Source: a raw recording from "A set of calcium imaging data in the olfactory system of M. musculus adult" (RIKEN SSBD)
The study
In vivo two-photon GCaMP imaging of sensory neuron cell bodies, their axon terminals in glomeruli, and mitral/tufted cells, comparing activity during nasal airflow and during odors at several dilutions.

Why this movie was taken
It is one of many odor trials, mostly narrow strips scanned at about 28 Hz to follow single sniff cycles. A tracheotomized living mouse expresses GCaMP3 (brighter when calcium rises) in mitral/tufted cells; that dendrites in glomeruli are filmed is inferred. Valeraldehyde 1:100 (inferred from the label) is given for 12 s, from about 55 s (inferred from signal timing in sampled trials, not recorded), under artificial sniffing, one cycle per 0.6 s (inferred). Both panels show the same 390 x 24 µm strip, 0.66 µm per pixel. Top: fluorescence, lightly smoothed. Bottom: dF/F against the 48-53 s mean, 4 µm blur: black no change, red to yellow to white increase, blue to cyan decrease. Detector offset is not subtracted, so percentages are approximate. Frames are 0.098 s apart, each averaging 3 scans, covering 48.0-75.9 s of 81 s. Motion and bleaching are uncorrected.

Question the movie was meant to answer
Does the calcium signal change around the odor period, and if so where, when and in which direction?

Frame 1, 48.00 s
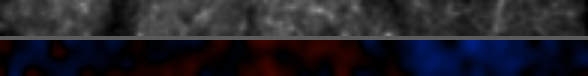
The strip probably crosses several glomeruli of the olfactory bulb, where mitral and tufted cells spread the tufts of their apical dendrites. Each glomerulus collects axons from sensory neurons sharing one odorant receptor; those axons release glutamate onto the tufts, while periglomerular and other local interneurons inhibit both sides of the synapse. Here GCaMP3 sits in the mitral/tufted cells, so it reports postsynaptic calcium entering through voltage-gated channels and NMDA receptors. Fine-grained neuropil forms about four territories of roughly glomerular width, parted by darker gaps that may be periglomerular cell bodies or vessels, and one thin process, perhaps a dendrite, runs through the dimmest territory.

The animal breathes through its trachea, so nasal air is drawn artificially, about every 0.6 s. Other work shows that airflow alone can excite some sensory neurons mechanically, giving these cells a sniff-locked rhythm before any odor. Valeraldehyde should test which glomeruli are excited, and which suppressed, on top of that.

For now the system is at pre-odor baseline. Calcium is slightly above its mean in the two middle territories and modestly below it in the dimmest one. That could be differing sniff phase or spontaneous activity, but one frame cannot separate these from noise or slight tissue motion.

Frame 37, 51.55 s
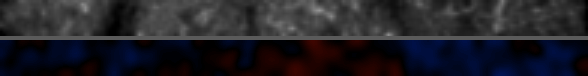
Before any odor, the sniff rhythm already runs through the bulb. Mitral/tufted tufts in the third territory gain calcium about every 0.6 s, near 48.6, 49.2, 49.8 and 50.4 s, and those in the fourth, dimmest territory rise in between, near 48.3, 48.9, 49.6 and 50.2 s. Each swing is only about a tenth of the baseline signal or less, yet the two run almost exactly in opposition. Each rise fills its own neuropil and stops near the borders, as expected if cells sharing one glomerulus receive common sensory input. Tissue motion would more likely shift neighbours too, and the structure holds still.

In other work, sensory axons and mitral/tufted cells lock to the sniff without added odor, and mitral and tufted cells prefer different phases (PMC7378796). Here, axons with different airflow sensitivity, inhibition that delays one territory, or a different mix of cell types could separate the third from the fourth.

The first territory carries a much smaller ripple roughly in step with the fourth, and the second shows no clear rhythm. The third's largest rise is at 49.2 s and the fourth's at 49.6 s, and later peaks are lower, so drive also varies from sniff to sniff.

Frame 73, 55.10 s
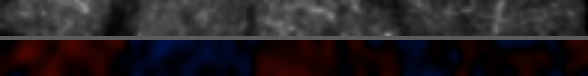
The bulb keeps alternating with the sniff, with no clear odor response yet. Airflow probably drives this rhythm, and even if valeraldehyde arrives at about 55 s, sensory axons and GCaMP3 both need time to respond.

Mitral/tufted tufts in the third territory gain calcium near 52.2, 52.8, 53.4, 54.0 and 54.6 s. Those in the fourth rise between these times, near 51.9, 52.5, 53.1, 53.8 and 54.9 s. Around 54.4 s the fourth's rise barely appears, and at 54.6 s it reaches its deepest trough, about 8% below its mean, just as the third peaks. Its thin process dips with it, so that dendrite shares the territory's sniff phase and motion need not be invoked. The alternation therefore persists while the strength of single sniffs varies.

The first territory ripples weakly with the fourth, then rises to about 5% above its mean by 55.1 s. This could be the first odor-driven input, but the gain barely exceeds its 53.7 s ripple. The second drifts up a few percent near 54.5 s and down again by 55.1 s. That change is too small to be evidence of inhibition.

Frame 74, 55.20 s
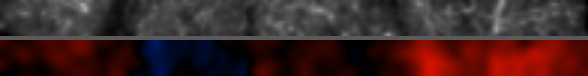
Mitral/tufted tufts in the fourth, dimmest territory take up calcium abruptly, going from near their mean to about 20% above it within about 0.1 s. That speed suggests a synchronous burst of glutamate from sensory axons, depolarizing many tufts together and opening NMDA receptors and voltage-gated channels. The rise fills most of the territory but is strongest in two patches, one near its inner border and one around and beyond the thin process. They could be separate glomeruli or unevenly driven tufts of one. The neuropil itself brightens while its structure stays nearly in place, so motion is a poor explanation.

The other territories barely join: the first stays modestly raised, the third hardly changes and the second remains slightly below its mean.

This is probably the first valeraldehyde response. In its earlier rhythm this territory would next peak near 55.5 s, so the rise comes at a fitting sniff phase. It is already about twice the size of the largest pre-odor peak, however, which makes an ordinary airflow-driven peak unlikely, though one unusually strong sniff is not excluded.

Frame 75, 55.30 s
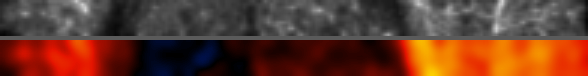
Mitral/tufted tufts in the first territory now join the burst, about 0.1 s behind the fourth: their calcium goes from slightly raised to strongly raised across most of the neuropil. In the fourth, calcium keeps climbing and spreads through nearly the whole territory, ending steeply at its inner border, so the formerly dimmest neuropil now stands out in raw fluorescence. Its two patches have largely merged, though both remain local maxima, so one or two glomeruli are still possible.

The third territory is raised no more than in its pre-odor sniff peaks, and the second is still partly below its mean. Such selectivity fits valeraldehyde activating certain receptors; the later start in the first probably reflects weaker or slower sensory drive, though GCaMP3 kinetics and frame averaging blur the timing.

A routine airflow peak can now be set aside: the fourth has risen by about half its baseline signal, five to six times its largest peak before odor.

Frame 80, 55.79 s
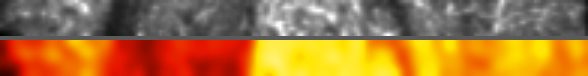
The odor response now recruits all four territories in sequence. Mitral/tufted tufts in the fourth and first gain calcium until about 55.5 s, then lose about a quarter of it. The third starts mainly at 55.3-55.4 s, fills to a steep border by 55.6-55.7 s and becomes the strongest, its fine neuropil brightening in place. Its dimmer outer part, with a bright patch, rises at the same moment, so it probably belongs to the same glomerulus or shares its input.

The second climbs last and weakest, about 0.4 s after the fourth, from near its mean to clearly raised by 55.8 s. Scattered light could contribute, as the gap beside the first also rises, but patches within its own neuropil brighten too.

So I read selectivity too early at 55.30 s: these territories differ in latency as well as strength. Receptors of differing sensitivity probably make their sensory axons fire at different times in the sniff; in other work such input latencies span about 250 ms across glomeruli (PMC8578712). The second exceeds that, so local inhibition or a weak input that must build up could add delay. The early decline in the fourth and first fits sensory drive fading within one sniff, with slow GCaMP3 decay hiding how completely.

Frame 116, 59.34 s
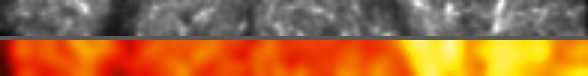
The odor response continues as a sniff-by-sniff rhythm on a raised floor. Mitral/tufted tufts in the first, third and fourth territories now rise and fall together about every 0.6 s without returning to baseline: near 57 s the fourth swings between about 85 and 119% above baseline and the first between 53 and 87%. The third has left its opposition to the fourth and peaks only about 0.1 s before it, so odor-driven input seems to override its earlier sniff phase. Each burst of sensory glutamate probably adds calcium that GCaMP3's slow decay carries into the next; similar inhalation transients on a sustained signal are known from other work (PMC8578712).

The third is strongest in the first sniff, near 95% at 55.9 s, but its peaks fall to about 78 and 71% in the next two and then hold. The fourth and first instead grow until about 57.3 s and ease slightly by 59 s. A general fall in odor delivery would not explain this, so the third's sensory axons probably adapt, or inhibition trims their input. The fourth's two patches are parted again by a weaker zone but pulse together.

The second climbs to about 40% by 56.4 s. Its smaller ripple crests as the others fall, which could mean later sensory drive or inhibition by their bursts.

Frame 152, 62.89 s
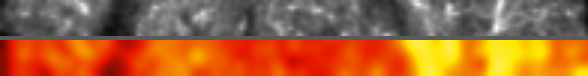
Under continuing odor, the strongly driven glomeruli are adapting while the weakest gains. Mitral/tufted tufts in the fourth still lead, but their sniff peaks fall from about 103 to 90% above baseline and their troughs from 72 to about 60%. The first declines by a similar share and the third more gently, and all three still pulse together with each sniff. The second moves the other way: its average rises from about 43 to 50%, so it exceeds the third whenever that one is in its trough.

Bleaching alone cannot explain this, because the second brightens under the same laser. More likely, sensory axons of the fourth and first slowly release less glutamate, through receptor adaptation or presynaptic inhibition, while the second's weaker input builds up. In other work, higher odor concentration makes glutamate input adapt in strongly responsive glomeruli and recruits slowly increasing input in weakly responsive ones (PMC8059884).

The second's ripples still crest while its neighbours fall. No territory drops below its baseline at any point in the sniff, so there is no net suppression; inhibition could still be limiting the excitation.

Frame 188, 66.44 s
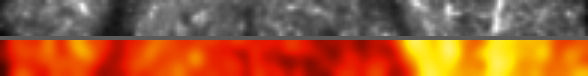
Adaptation goes on under continuing odor, and it is steepest in the third territory. Its mitral/tufted tufts lose about a third of their sniff peak, from about 61 to 43% above baseline, and their troughs sink toward 24%. The fourth falls only from about 90 to 80% at its peaks and the first from 62 to 56%, and all three keep their 0.6 s rhythm. Slow receptor adaptation or growing inhibition acting more on the third could explain the difference. Bleaching is a poor explanation, because the second does not share the loss.

The second territory holds near 50% on average, about level with the first, and now stands above the third at most moments. At 64.1 s it crests at about 62%, across its neuropil, while its neighbours are falling. This is not an isolated burst: it is the tallest in a run of ripples, with crests of about 53% at 63.7 s and 57% at 64.8 s, that fall roughly opposite to the fourth's peaks. Its tufts are therefore probably driven later in each sniff, or released as neighbouring activity and the inhibition it recruits fade. Why this one sniff was stronger cannot be told from a single event.

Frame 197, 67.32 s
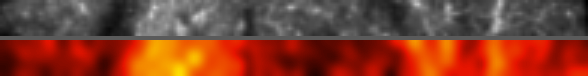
The bulb begins losing its odor drive here, close to the presumed end of valeraldehyde at about 67 s. The sniff rhythm shows it: mitral/tufted tufts in the first and third territories dip at 66.5-66.6 s and gain calcium by 66.7-66.8 s, while the fourth recovers by 66.9 s. One sniff later, that upswing is missing apart from a brief pause in the third's decline. By 67.3 s, the third is barely above baseline, the first only weakly raised, and the fourth has lost more than half of its 66.9 s level in 0.4 s. With less glutamate arriving, calcium pumps and exchangers probably clear the residue, though one weak sniff could look similar.

The second territory instead becomes the strongest, across its own neuropil. Most of this comes from its neighbours falling: its own rise, from about 40 to 55% above baseline, is little larger than its earlier ripples. Its input may outlast theirs, or it may be losing inhibition from them.

The third's 66.7 s peak is only about half the height it had early in the response, so its adaptation during odor was real rather than an effect of sniff phase.

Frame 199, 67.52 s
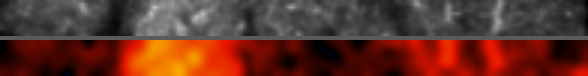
The odor-driven excitation keeps collapsing in three territories. In the fourth, mitral/tufted tufts should have recovered by about now, one sniff after their 66.9 s upswing, but they lose calcium at each step and the outermost neuropil comes close to baseline. This strengthens the reading that valeraldehyde input is ending, and makes a merely late upswing less likely. The first and third also fade to near baseline; tiny spots below it are too small to call inhibition.

Within the fourth, calcium lingers along the thin process and a second bright process nearer the inner border. These may be thicker dendrites, which have less membrane per volume and so clear calcium more slowly, though the unsubtracted offset understates changes in the dim neuropil around them.

The second territory barely softens and keeps its steep borders. GCaMP3's slow decay alone would not spare it while its neighbours fall, so its tufts are probably still being excited, by later sensory input or by release from inhibition.

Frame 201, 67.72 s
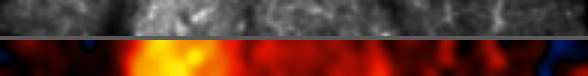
The third territory is not switching off: a new synchronous input reaches its mitral/tufted tufts. They are weak and patchy at 67.6 s, then gain calcium across nearly the whole neuropil by 67.7 s, including the bright outer patch. The second territory also climbs to a new high, so its softening was brief and its tufts are clearly being excited, not just clearing calcium slowly.

This corrects my 67.52 s reading that the third was simply fading. Its upswing comes about 1 s after the one before it, which is not a whole sniff, but it falls where the rhythm seen before odor would place it, building toward a peak near 67.8 s. As valeraldehyde leaves, the third therefore seems to return from the odor's sniff phase to its earlier one. Airflow could set that earlier phase, though residual odor or rebound from inhibition is possible.

The first stays near baseline. The fourth keeps losing calcium, even along its processes, and part of its outermost neuropil drops below baseline, perhaps early suppression, although signal there is dim and noisy.

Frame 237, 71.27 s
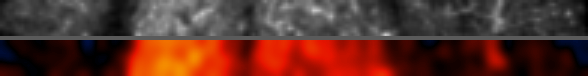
The odor's end leaves excitation in two glomerular territories rather than a uniform return to rest. Mitral/tufted tufts in the second peak at about 70% above baseline at 67.8 s, then ease to near 45% by 71.2 s through five more ripples. The third oscillates with the sniff: its peaks grow from about 29% at 67.8 s to 42% by 69.0 s and then hold, and its troughs stay near 20%. Its excitation is therefore truly raised, and not only caught at a peak. The second's crests now coincide with the third's. Residual valeraldehyde on sensitive receptors, input that decays slowly, or release from lateral inhibition could sustain this drive; in other work, some glomeruli receive glutamate that returns only slowly after odor (PMC8059884).

The fourth dips about 5% below baseline at 68.4 s, then resumes small sniff peaks, about 10 to 14%, near 68.7, 69.4, 70.0 and 70.6 s. These fall in the third's troughs, so the opposition seen before odor has returned. The thin process follows the same rhythm on a higher floor, rising to about 26% by 70.0 s, which suggests renewed dendritic input rather than just the slow clearance I proposed at 67.52 s, although a slight sideways drift may exaggerate its edges. The first stays near baseline.

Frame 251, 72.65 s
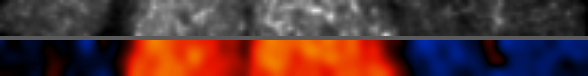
The third and fourth territories remain driven in alternation by the sniff. Mitral/tufted tufts in the third gain calcium at 71.5, about 72.0 and 72.7 s and lose about half of it between, roughly every 0.6 s. The fourth is weak or below baseline at those peaks and recovers, less fully at 72.4 s, as the third falls. The structure stays nearly in place, so motion is an unlikely cause. Sensory axons with different thresholds or airflow sensitivity probably fire at different sniff phases; lateral inhibition could sharpen the contrast. The third's swings are now about twice as large as before odor and ride on a floor of nearly 20%, so more than the earlier rhythm has returned.

The fourth's drop below baseline is partly an ordinary trough, since its reference averages whole sniffs. Its peaks are also getting lower, however, so its average is sinking too, and the 72.7 s dip is broader.

The second ripples weakly in step with the third and stays high. Because GCaMP3 follows the third's falls within 0.3 s, slow decay alone cannot explain this: the second's tufts probably receive prolonged drive through the cycle. The first stays near baseline.

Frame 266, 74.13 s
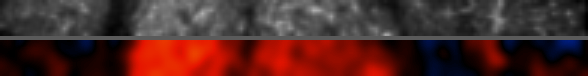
The post-odor bulb keeps following the sniff, but two glomerular territories remain more excited than before valeraldehyde. Mitral/tufted tufts in the third gain calcium near 72.7, 73.2 and 73.8 s, spaced as successive sniffs, and the last rise takes about 0.2-0.3 s, as expected for a synchronous burst of sensory glutamate. Even at the low points near 73.5 and 74.1 s, this neuropil stays about 20% above its pre-odor mean, so a simple return to the airflow rhythm is not enough; lingering odor or raised excitability probably adds to it. The second ripples clearly in step, on a higher floor.

The fourth is most depressed at or just after the third's peaks, about 10% below baseline. Its partial recoveries near 72.9 and 73.5 s still leave much of the neuropil below baseline, favouring mild post-odor suppression or weakened drive beyond an ordinary trough, though bleaching could contribute. By 74.1 s calcium returns to near baseline in much of its neuropil. Its thin process rises and falls at the same moments on a slightly higher floor, so that dendrite probably shares the sniff-timed input. A slight sideways drift may exaggerate the difference at its edges.

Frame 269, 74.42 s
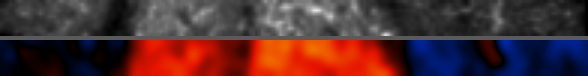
A new sniff-locked burst reaches the third territory's mitral/tufted tufts. Their calcium is still low at 74.2 s, jumps across nearly the whole neuropil by 74.3 s and climbs further by 74.4 s, about 0.6 s after the 73.8 s peak. The fine neuropil brightens in place, so synchronous sensory glutamate is a better explanation than motion.

The fourth territory moves the opposite way, ending below baseline almost throughout. Parts of it are already slipping at 74.2 s, before the third rises, so the third's burst probably does not start the fall; fading sensory drive at this sniff phase could, with lateral inhibition perhaps deepening it afterward. Its thin process weakens at the same time, staying raised only along part of its length, so it follows the territory's rhythm.

The second softens slightly and does not join the third's rise within this interval, although its crests near 73.2 and 73.9 s came with the third's. Its coupling to the sniff therefore varies from one cycle to the next, on steadier underlying drive. The first stays near baseline.

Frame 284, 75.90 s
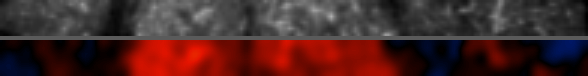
About 9 s after the presumed odor end, the bulb still shows sniff-locked alternation on top of lasting excitation. Mitral/tufted tufts in the third territory peak at 74.4, 75.0 and 75.6 s, three successive sniffs of nearly equal height, about 40% above their pre-odor mean. The second crests near 74.6, 75.1 and 75.6 s, so its delay behind the third shrinks from about 0.2 s to none. That does not support a fixed later phase; a weakly modulated, steadier drive with a variable sniff ripple fits better.

Both territories stay above their pre-odor mean even at their low points, so lingering odor or raised excitability probably persists. The second is easing slowly: its average over a sniff is now about 28%, against 32% two seconds earlier, while the third hardly declines.

The fourth is lowest at or just after the third's peaks and rises between them, its neuropil around the thin process exceeding baseline at 75.9 s. Bleaching or fixed suppression alone therefore cannot explain its dips; sniff-phased drive, perhaps with lateral inhibition, fits better. The first stays near baseline.

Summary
In the olfactory bulb, sensory axons carrying one receptor type converge on a glomerulus and excite mitral/tufted tufts, while local interneurons restrain both. GCaMP3 here reports the tufts' calcium. About four territories, probably glomeruli, are seen. Before odor (48-55 s) the third and fourth already pulsed with the sniff every 0.60 s, in opposition, by about a tenth of baseline or less. At 55.2 s calcium rose abruptly in the fourth, then in the first (about 0.1 s later), third (about 0.2 s) and second (about 0.4 s). During the response the first, third and fourth pulsed nearly together on a raised floor, and the second crested as they fell. The fourth stayed strongest but lost about a third of its peak height by 66.9 s, the third about half, while the second slowly gained.

From about 67 s the first and fourth fell to near baseline within a second. The second rose to a new high at 67.8 s, and the third resumed its earlier sniff phase, again opposite to the fourth. Both remained raised to 75.9 s. Sensory input at different phases, shaped by adaptation and inhibition, probably explains this.

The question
Yes: calcium changes, mainly upward, in all four territories. It starts at 55.2-55.8 s, is sustained but adapting until about 67 s, and then diverges: the first and fourth fall while the second and third stay excited. Decreases are small: the fourth dips below baseline after 67.7 s, clearest at 72-75.7 s, partly as a sniff trough. The frames at 55.30, 66.44, 71.27 and 75.90 s show this sequence.

The movie answers where, when and in which direction clearly. Three sister trials of the same field repeat the recruitment order, the second's persistence and the opposition of third and fourth after odor; in one, everything starts one sniff later. That makes chance unlikely, but odor timing is inferred and there is no odor-free control, so valeraldehyde as the cause is only partly shown. The fourth's post-odor dip varies between trials, from almost absent to about 20%. Bleaching and the offset make small changes uncertain.

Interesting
1. The second territory responds last and weakest, gains while its neighbours adapt, and outlasts the presumed odor by about 9 s, in all four trials. Lingering odor on sensitive receptors, slowly decaying glutamate input, or release from lateral inhibition could sustain it. In other work some glomeruli show slowly building or slowly decaying glutamate input (PMC8059884). The persistence is clear, its cause unknown. Measure odor at the nostril, vary concentration and image sensory terminals in the same glomeruli.

2. Odor switches the third territory's sniff phase. It opposes the fourth before and after, but peaks within about 0.1 s of it during odor. Odor and airflow may drive its axons at different phases, with inhibition sharpening the contrast. I am confident of the switch, less of its cause. Record sniff pressure, then stop airflow or block GABA receptors.

3. In trial 1 of this field the third pulses with the fourth before odor and opposes it only afterwards. The opposition at the start of this movie may therefore be an aftereffect of earlier odor rather than a fixed airflow phase. Confidence is moderate, because it rests on one trial and the trial order comes from file names. Film many odor-free sniffs before the first odor, and lengthen the pauses between trials.

